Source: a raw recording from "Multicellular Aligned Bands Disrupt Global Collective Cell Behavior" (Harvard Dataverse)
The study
The authors confine primary pig aortic valve interstitial cells to microcontact-printed circular collagen islands, nominally 400 µm across, on polyacrylamide gels of about 20 kPa, and follow how the cells behave collectively. Separate experiments image untreated islands daily or deplete calcium with EDTA.

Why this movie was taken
It is one of several 24 h time-lapses of single untreated islands, made to follow cells continuously rather than once a day. No stimulus is recorded, and culture age at the start is unknown. The cell type is inferred from the paper, as the files are unlabelled. Grey is phase contrast. Red is the authors' overlay, inferred to be propidium iodide (nuclei of dead cells), reportedly applied at the start; its brightness is uncalibrated, so fading does not show recovery or clearance. There are 50 frames, with no printed clock or scale; about 30 min per frame (about 24.5 h in all) and about 1 µm per pixel are inferred. The crop follows the island, so its drift is partly removed; any black margins lie outside the camera field. Grey was divided by each frame's median; abrupt whole-frame changes in focus or shading are artefacts. The movie was not selected for what it shows and may be uneventful.

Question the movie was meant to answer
How do the shape, arrangement, movement, number and survival of cells on a confined island change, if at all, over about a day, and where?

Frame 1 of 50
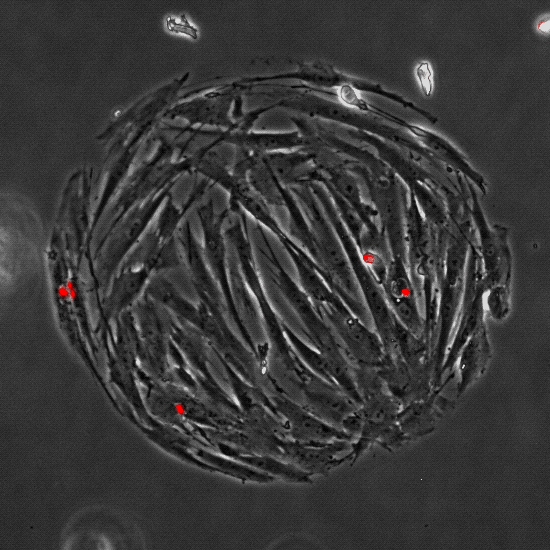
Valve interstitial cells are the fibroblast-like cells that maintain aortic valve matrix, and when activated they become contractile myofibroblasts. Here they grip a collagen disc through integrin adhesions and pull on a compliant gel with actomyosin. The bare gel around the disc offers little to hold, so the cells must share one bounded patch, where crowding, cell-cell contact and collective tension act together. The movie asks whether this untreated community rearranges, divides, dies or detaches over a day.

At the start the island is already a nearly continuous, crowded sheet of long spindle cells, so attachment and spreading are well past. Cells at the rim lie along the boundary, as elongated cells commonly do when an edge blocks outward migration. Interior cells instead form an array that crosses the disc between two convergence zones, a tight one at the lower right margin and a looser one inside the upper left. Such a pair is what spindle cells confined to discs form elsewhere (PMC8767198). Narrow gaps between cells may reflect cells pulling themselves taut, though force is not measured here.

Most cells look spread and intact. Propidium iodide marks only a few nuclei, two inside the array and others near the rim, indicating scattered membrane-compromised cells. A rounded, refractile cell on the rim could be dividing or loosening; one frame cannot tell.

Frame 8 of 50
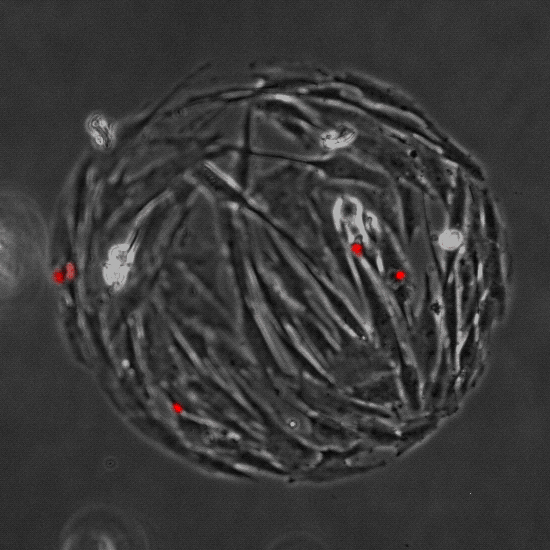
The cells keep rearranging over about 3.5 h while the sheet holds together, and the first brief roundings appear. The rim cells close up into a smoother, more continuous circumferential band, drawing in bulges, whereas the interior array still runs across the disc. Tension along the boundary, or crawling that the bare gel turns back, could produce this.

Individual cells change shape faster than the sheet does. The refractile cell at the upper rim had flattened again within a frame, so it was not irreversibly detaching. At about 1.5–2 h three more cells, on the upper right rim, beside the lower left dead nucleus and in the right interior, each round up for one frame and flatten by the next; quick divisions are possible, but no daughters are resolved. Later, a spindle in the interior shortens over several frames into a rounded body beside a dead nucleus, and another, inside the opposite rim, rounds up within about an hour into a lobed body. Both may be entering division or losing adhesion; daughters or detachment would decide.

The marked nuclei persist, with no convincing new death inside the sheet. The loose bodies now on the island drifted in from outside and are not its own casualties.

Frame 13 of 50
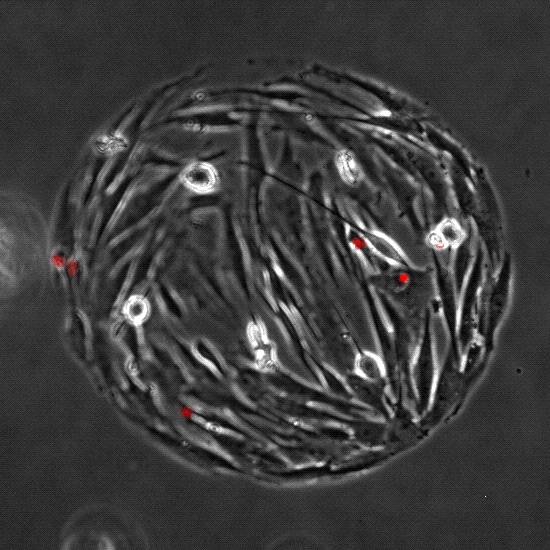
The island is now proliferating: rounded cells keep appearing across interior and rim, and some become pairs. In the lower interior, one cell is a smooth ring, a two-lobed body half an hour later, then a narrow spindle shape; a second goes from ring to pair. This brief, reversible rounding fits mitosis, in which cells partly release their adhesions, stiffen their actin cortex, divide and re-spread. Both pairs separate roughly along the neighbouring spindles, so division probably preserves the array's alignment; in other cells, retraction fibres help orient it.

The rounded cell beside the dead nucleus re-spreads into spindles over about 2 h, so it did not detach. The lobed body inside the opposite rim is gone by the next frame, leaving no obvious hole; daughters re-spreading is likelier than loss, but unproven. Upper interior and rim cells have newly rounded.

The original dead nuclei persist. A faint propidium iodide outline appears only on a loose refractile body, so death within the sheet is not clearly rising.

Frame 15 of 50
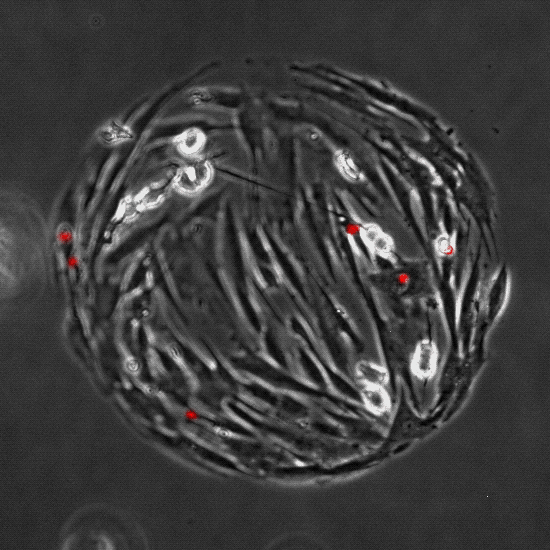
Proliferation continues, with several cells at different mitotic stages at once rather than in step. The rounded cell inside the left rim becomes a pair within half an hour, and by the current frame narrow, re-spread cells occupy its place. The lower interior pair also flattens back into the array. In the upper interior, an oval cell becomes an elongated, beaded chain, probably daughters blebbing as their cortex relaxes and they re-spread along their neighbours. The persistent round cell beside it has dark processes, probably retraction fibres that keep it anchored and guide re-spreading.

Near the dead nuclei, one spindle becomes two-lobed within a frame and another shortens into an oval with a dark central bar, possibly a metaphase plate. The two round cells where the array converges may be daughters or separate neighbours; sampling is too sparse to tell.

No new nucleus in the sheet takes up propidium iodide, so this rounding still fits division better than death. The rim's two dead nuclei move apart, suggesting local cell movement.

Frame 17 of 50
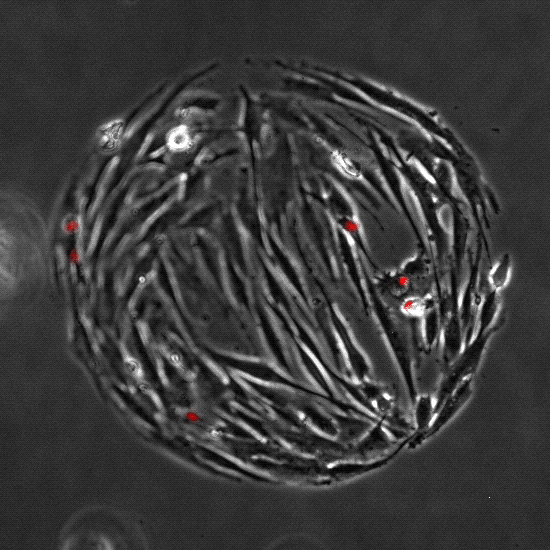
The sheet completes several divisions while gaps widen within it. The oval cell with the dark bar becomes two narrow bodies joined end to end, then these separate along the array, one moving toward the convergence point. This strongly supports mitosis and oriented daughter separation. The lobed cell beside the dead nucleus re-spreads within half an hour, the beaded chain has given way to spindles, and the right-rim bulge briefly rounds into two bodies before elongating again, probably another division. In the upper interior one round cell has flattened, while a ring beside it stays rounded.

Around the central dead nucleus, a broad, flat cell or sheet fragment retracts into a ragged-edged patch, enlarging the cell-free space beside it. Neighbouring spindles look narrower and tauter, so actomyosin tension or loss of adhesion may be opening gaps along the array faster than daughters fill them.

The nearby body carrying propidium iodide is not a new death in place: it is the loose one from the right, moving roughly 55–60 µm in one half hour and about 25 µm in the next, faster than cells normally crawl.

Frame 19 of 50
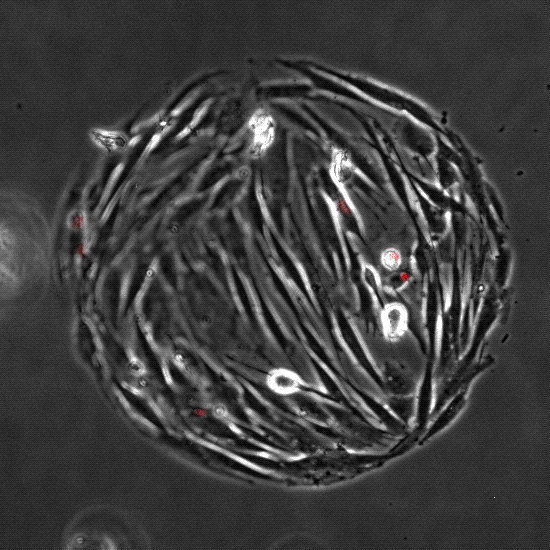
The island is still dividing. As older rounded cells flatten, three spindles newly round up. In the lower interior one swells within half an hour, then becomes an oval still tethered at both ends by thin processes, probably retraction fibres that keep its place in the array. Beside the central gap, a refractile ring appears where a long spindle had stretched toward the convergence point. At the top, the long spindle's upper part apparently rounds in one frame and turns lumpy in the next. That lumpiness probably reflects cortical blebbing around cytokinesis, though two daughters are not resolved. The looser, upper convergence of the array, which had sat inside the upper left interior, now lies close to the top margin, so the spindles span the disc more fully.

The central ragged patch keeps shrinking around its dead nucleus, while a flat, granular patch appears nearer the convergence point, perhaps a cell re-spreading. Rounding itself probably adds to the gaps by withdrawing spread area temporarily. The right-rim bulge flattens back into the band. Propidium iodide marks no clear new death in the sheet; the labelled loose body only shifts around the old nucleus.

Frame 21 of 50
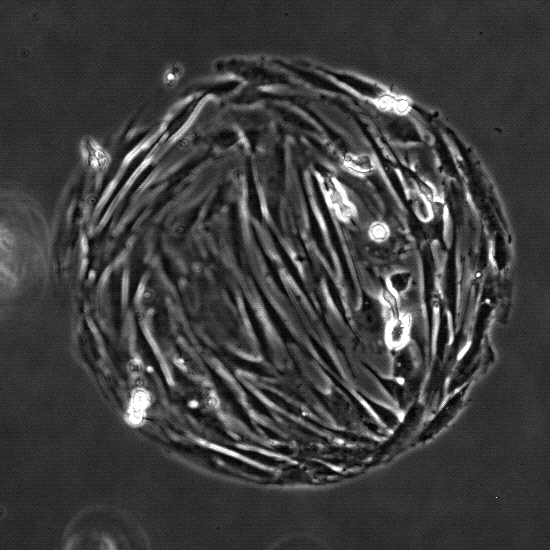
The island completes at least two more divisions while other cells enter, so proliferation remains unsynchronised. The tethered lower interior oval becomes two small bodies roughly 60 µm apart along the array within half an hour, then both flatten into spindles, directly supporting oriented division. At the lower left rim a cell rounds into a ring and then a tight pair lying obliquely to the rim; two touching spheres at the upper right rim, lined up along it, are probably sister cells too.

The lumpy upper cell re-spreads, consistent with its suspected division. Other rounding is less certain: the ring beside the central gap briefly looks double but remains a refractile body, and a right interior cell rounds then elongates without two daughters resolving. At the top margin, cells extend across a thin spot, restoring the rim band.

The patch around the central dead nucleus is now a compact dark triangle. A ragged refractile cell near the other interior dead nucleus could be dividing or retracting. Fading propidium iodide cannot show clearance or recovery.

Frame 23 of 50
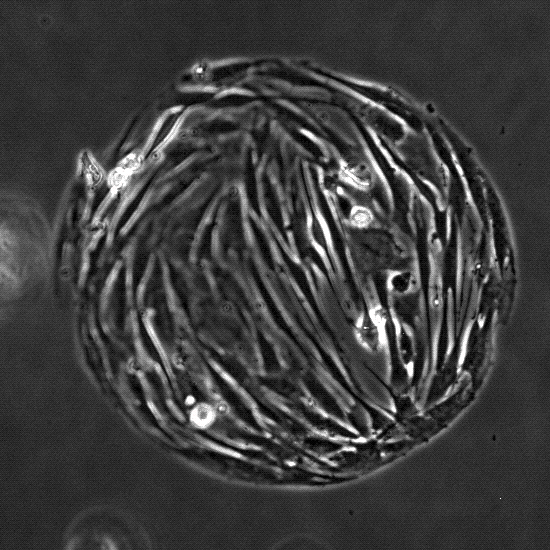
Division continues, and daughters rejoin the sheet quickly. The paired spheres on the upper right rim and the tight pair at the lower left rim flatten into spindles within half an hour, with no hole left, which supports their being sister cells. Meanwhile a cell inside the upper left rim rounds into a ring, then becomes a lobed pair lying along its neighbours, and another cell rounds up in the lower interior. The ring near the convergence point gives way to a dark, branching cell that narrows into a spindle, beside a persistently refractile, lobed body. Division is likely there, but unproven.

Within the central gap, a thin granular sheet with a ruffled edge spreads next to the compact dark triangle, so a neighbour or daughter is probably crawling into the space by lamellipodial protrusion. At the top rim, a cell tip advances along the boundary, and the lower right notch fills, so the rim is still closing.

The round body that carried faint propidium iodide remains beside the gap. No clear new death appears.

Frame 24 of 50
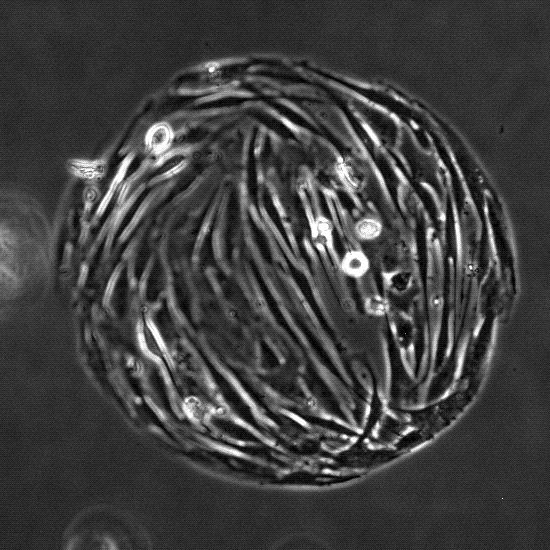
The island keeps cycling between division and re-spreading, while its array loosens where it converges. The lobed pair inside the upper left rim flattens into narrow cells lying along their neighbours within half an hour, supporting division, as an adjacent spindle rounds into a ring. The lower interior ring becomes a flatter, granular body among spindles, probably re-spreading, though daughters are not resolved. Beside the central gap, bright, narrowed spindles give way to a smooth ring and a lumpy body, consistent with mitotic entry and possible cytokinesis, but one frame cannot prove either.

Near the convergence point, the lobed body is gone, leaving open space and a smaller refractile body farther up the gap; whether it divided, moved or detached is unresolved. Cells there no longer meet at a point: a dark, curved spindle crosses the space and a smooth concave edge borders the right-hand cells. Released attachments would let actomyosin tension bow such an edge. The granular sheet has also receded, so gap filling was not sustained. No clear new propidium iodide uptake appears.

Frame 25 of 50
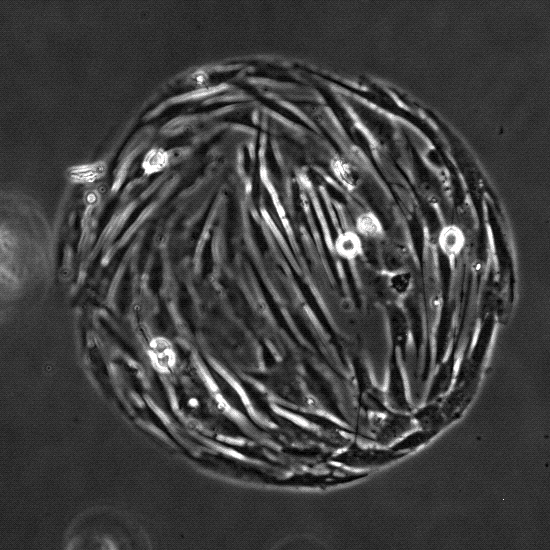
The convergence point partly re-forms, so the loosening I described was temporary. The smooth concave edge gives way to right-hand spindles meeting again near the rim, and flat, angular cells occupy the space the curved spindle crossed. Renewed protrusion and adhesion probably let these cells pull against anchors again, although the central gap remains open. The small refractile body in that gap is gone; re-spreading and detachment are both possible.

Division-like rounding continues. A bright lower left spindle becomes a lobed refractile body trailing a thin process within half an hour, and a right interior spindle becomes a smooth ring. The upper left ring turns smaller and lumpy, perhaps entering cytokinesis, but daughters are unresolved. The lumpy body beside the gap flattens into narrow spindles and the lower interior granular body also disperses among its neighbours, which favours re-spreading over death. The nearby ring stays rounded, so its fate remains open. No clear new propidium iodide uptake appears.

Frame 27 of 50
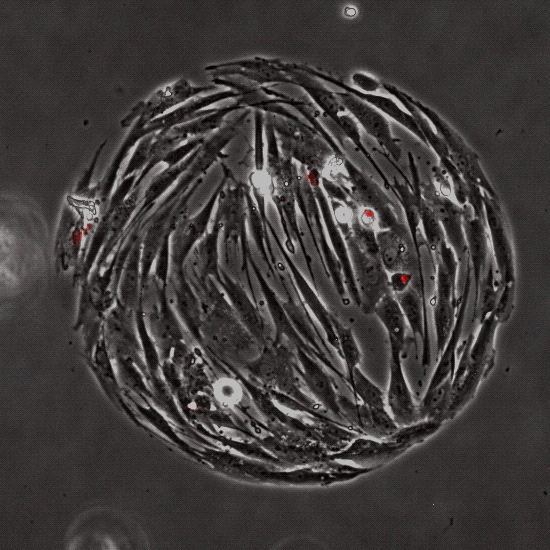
The island keeps dividing while its rim loosens locally. The right interior ring splits within half an hour into two refractile bodies along the neighbouring spindles; the lower one then flattens while the upper lags, strongly supporting oriented division. The ring beside the central gap elongates into a double-lobed body, but only one round body remains clear, so two daughters are unproven. The upper left ring disperses among narrow cells, favouring re-spreading.

Two spindles newly round up: one in the lower interior becomes a ring, and one below the top rim stays tethered by a thick process, probably a retained adhesion. The lower left lobed body turns angular, then granular and beaded; blebbing daughters or fragmentation could explain this.

Cell tips project from the left and upper rim, beside a new notch, while an oval cell bulges at upper right, so the rim's earlier smoothing partly reverses. Propidium iodide reappears abruptly with the focus change, mainly at previously known dead nuclei and loose bodies, so it does not show a wave of death.

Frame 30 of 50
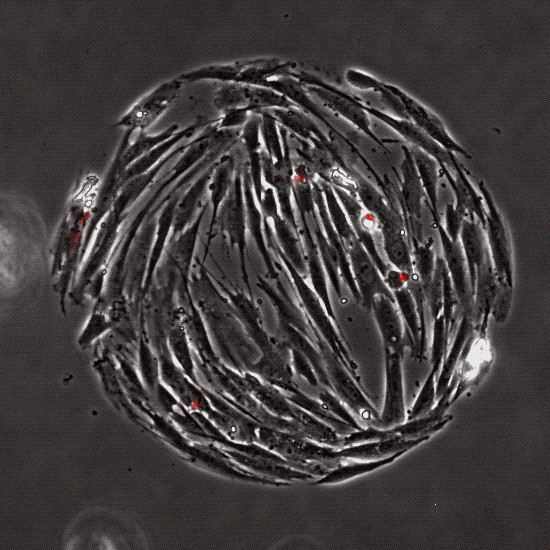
Several cells finish mitosis and return to spindle form, while others round up, now including cells on the rim. The lower interior ring becomes a chain of refractile, lobed bodies lying along its neighbours within half an hour, then flattens, supporting oriented division. Beside it, a second cell appears as an oval, shrinks to small paired bodies a frame later, and then merges with the array, a probable division. The tethered cell below the top rim elongates and narrows into spindles, and the round cell near the labelled loose body does likewise; neither shows a clear pair of daughters.

A left-rim cell rounds into a ring, then turns dark and angular beside a notch, while an oval on the right rim becomes a bright, lobed body, possibly dividing. A space opens between the upper-left rim band and the array, perhaps because the spindles pull inward faster than cells spread. The central gap remains open, so these divisions have not filled it. Propidium iodide still marks known sites, with no clear new death.

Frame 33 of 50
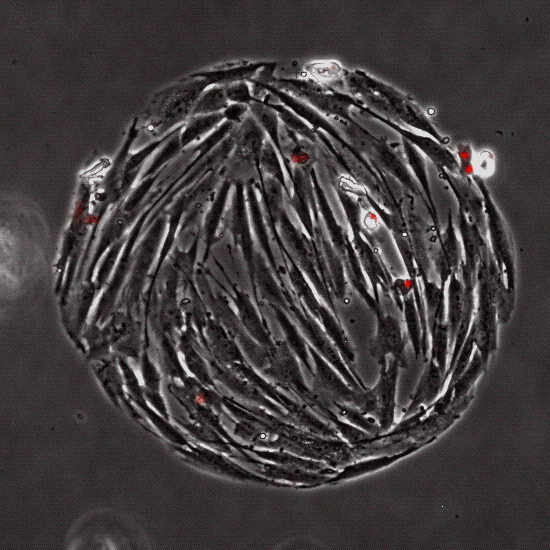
Re-spreading and crawling now outpace retraction in several places, so the island closes some of its gaps while keeping its aligned array. The bright, lobed right-rim cell draws out along the boundary within half an hour and flattens by the next frame, favouring completed division over detachment, though sister cells are not clearly resolved. The dark, angular left-rim cell spreads into its notch, and rim cells and fanning spindles reoccupy the upper-left space, so that opening was temporary.

Flat, ragged cells, probably protruding by lamellipodia, spread into the convergence end of the central gap and shorten it; cells also cover much of the bare lower interior. Closure is not uniform: between the labelled loose body and the dark triangular remnant, a thin strip gives way to a clean, straight-edged opening, probably through retraction under tension.

The propidium iodide-positive cluster at the upper right rim arrived from outside, so it is not new death in the sheet. A round body also appears on the outer edge of the top rim and half an hour later carries a faint propidium iodide trace. The rim beneath it is unbroken, so it is probably another damaged arrival, although a rounded rim cell cannot be excluded.

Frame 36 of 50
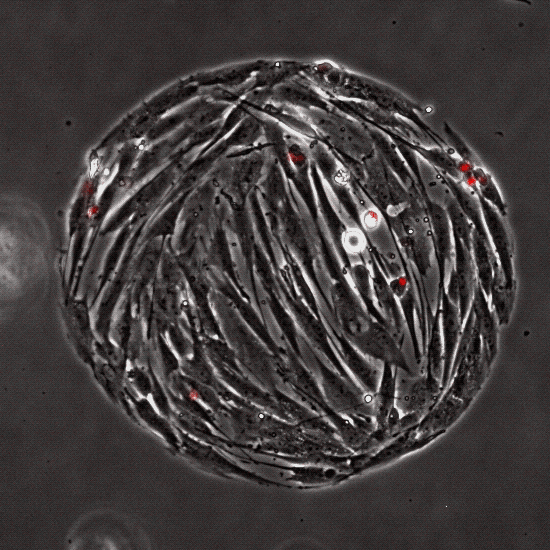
The sheet is closing part of its central gap by cell spreading rather than division alone. Between the dark triangular remnant and the lower right rim, a broad, flat cell advances until the smooth-edged opening, still a small hole at 1 h, is covered by 1.5 h. Progressive filling like this fits lamellipodial crawling, with new adhesions replacing lost ones. The straight-edged opening above the remnant persists.

Below the top rim, the fan of spindles breaks up into flatter cells and a long spindle crossing the array, so local alignment is being remodelled. Beside the labelled loose body, a narrowed spindle gives way to a large ring within half an hour, probably mitotic entry. The lobed refractile body above it is one of the loose bodies that drifted in early, not a rounded cell of the sheet.

At upper right, the arriving refractile sphere vanishes within a frame, leaving a third propidium iodide spot, probably the collapsed corpse of that arrival. The round body on the top rim flattens into a dark, granular patch that keeps its weak propidium iodide, consistent with a damaged body settling onto the rim. A very faint spot also appears in the sheet, right of the new ring: a possible new death, but barely above background and unconfirmed.

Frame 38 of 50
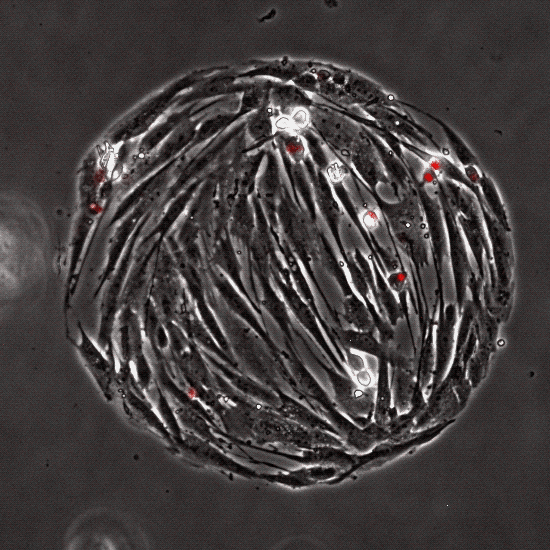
A further cluster of divisions runs through the island, while the flat cell that had covered the central gap pulls back. The large ring beside the labelled loose body becomes two elongated bodies along the array within half an hour, then re-spreads into spindles, confirming mitosis. A cell below the top rim rounds up, as does one near the convergence point; each becomes a touching pair half an hour later, probably sister cells. The lower pair lies along its neighbours, while the upper one lies across them, close to where the array converges. At the bottom rim, paired bodies appear and flatten between frames. At the left rim, a cell beside the loose body that settled there early swells into irregular bright lobes, then narrows again within half an hour; division with blebbing is possible, but daughters are not resolved.

The broad flat cell narrows to a dark strip, reopening space beside it, so the closure was not lasting. Renewed contraction or lost adhesion probably outpaced protrusion.

At upper right, the two bright propidium iodide spots shift inward together, leaving the dim one at the rim: moving corpses, not new deaths. The faint interior spot stays unconfirmed; the pale, smooth-edged patch growing nearby could be a bleb or a small hole in the sheet.

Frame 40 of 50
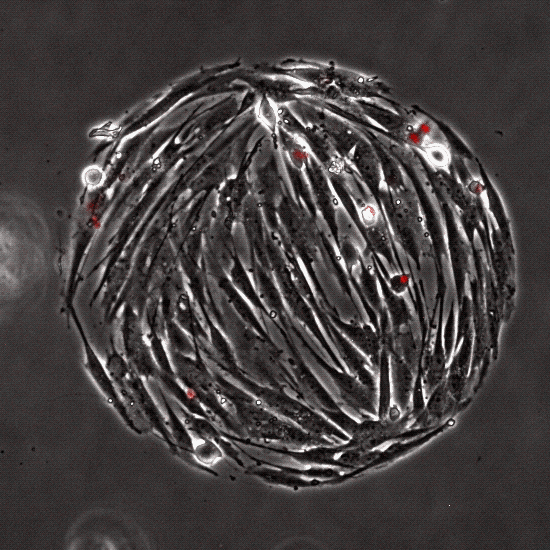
The island absorbs its latest daughters and starts more divisions, while its array draws tightly onto two opposite poles. Both touching pairs, below the top rim and near the convergence point, flatten within half an hour and leave spindles without a hole, supporting division. Spindles below the top rim now meet at a sharper focus opposite the lower right one, tightening a two-ended arrangement the island has had from the start. Spindle cells in discs elsewhere settle into just such a pair of alignment defects (PMC8767198), where compressive stress may concentrate (PMC8478414).

The next rounding is on the rim: by the second half hour a ring appears at upper right, a sphere on the left and a tethered body at lower left, all probably mitotic but unproven. The two corpses beside the new ring shift about 35–40 µm, mostly along the rim, as it forms, probably carried by moving cells.

The spiky loose body at the left rim shifts to the island's outer edge, so it is coming free rather than being shed by a dying cell of the sheet. The pale patch narrows, then disappears, so a transient hole fits as well as a bleb. The faint propidium iodide spot does not persist in place, so new death remains unconfirmed.

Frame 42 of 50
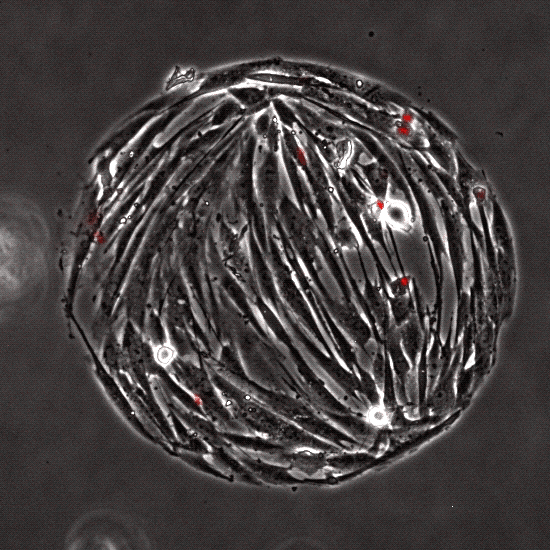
The island completes a rapid round of division at its edge and upper pole, then a new set of cells rounds up. The left-rim sphere and a spindle at the upper focus each become a touching pair within half an hour, as does an elongated body at the bottom rim. All then flatten, so daughters probably rejoin without losing the aligned array. The upper-right ring stretches and flattens too, but its daughters are not resolved.

In the last half hour, a broad cell beside the labelled loose body gives way to a large ring, exposing bare space down to the dark remnant. Thin strands crossing it are probably retraction fibres or taut spindles. At the lower convergence point, a thick spindle likewise gives way to a ring, and another forms in the lower left interior.

The labelled loose body is pressed against the new ring and its refractile outline is partly lost there, while its compact propidium iodide spot stays with it, so this is not new death. The spiky loose body slides about 95 µm along the outer edge of the rim in half an hour, too fast for crawling, as expected of something weakly attached.

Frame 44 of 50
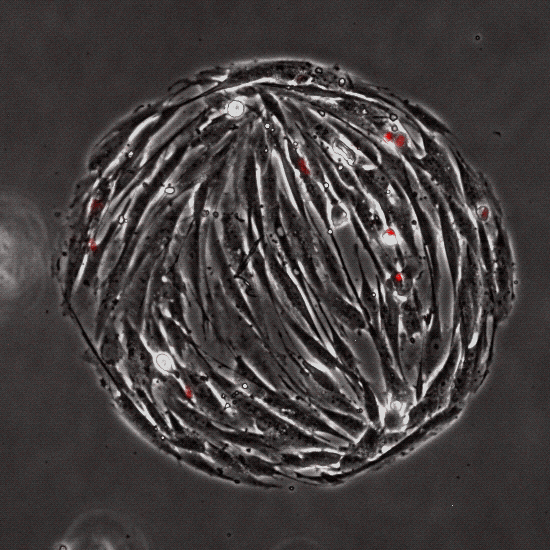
The island resolves two of its three rounded cells while keeping the two-pole array. The large ring beside the labelled loose body becomes a cluster of lobes within half an hour, then gives way to elongated cells, probably daughters blebbing and re-spreading. Cells now cover much of the space to its right, down to the dark remnant, though the gap on the remnant's other side stays open. At the lower convergence point, the ring becomes a pair that partly flattens into a dark-centred, ruffled body, supporting division.

A new cell rounds at the upper focus and stays spherical. The lower left interior cell has remained round for about 1 h, so mitosis is plausible but unproven.

The labelled loose body is again clearly refractile, with its propidium iodide spot at its edge, and lies nearer the remnant. The spiky loose body floats off the rim and disappears; it came from outside, so no cell of the sheet is lost with it. Faint propidium iodide at the top rim lies near where a weakly labelled body collapsed about five hours earlier, so it is probably that remnant rather than a new death.

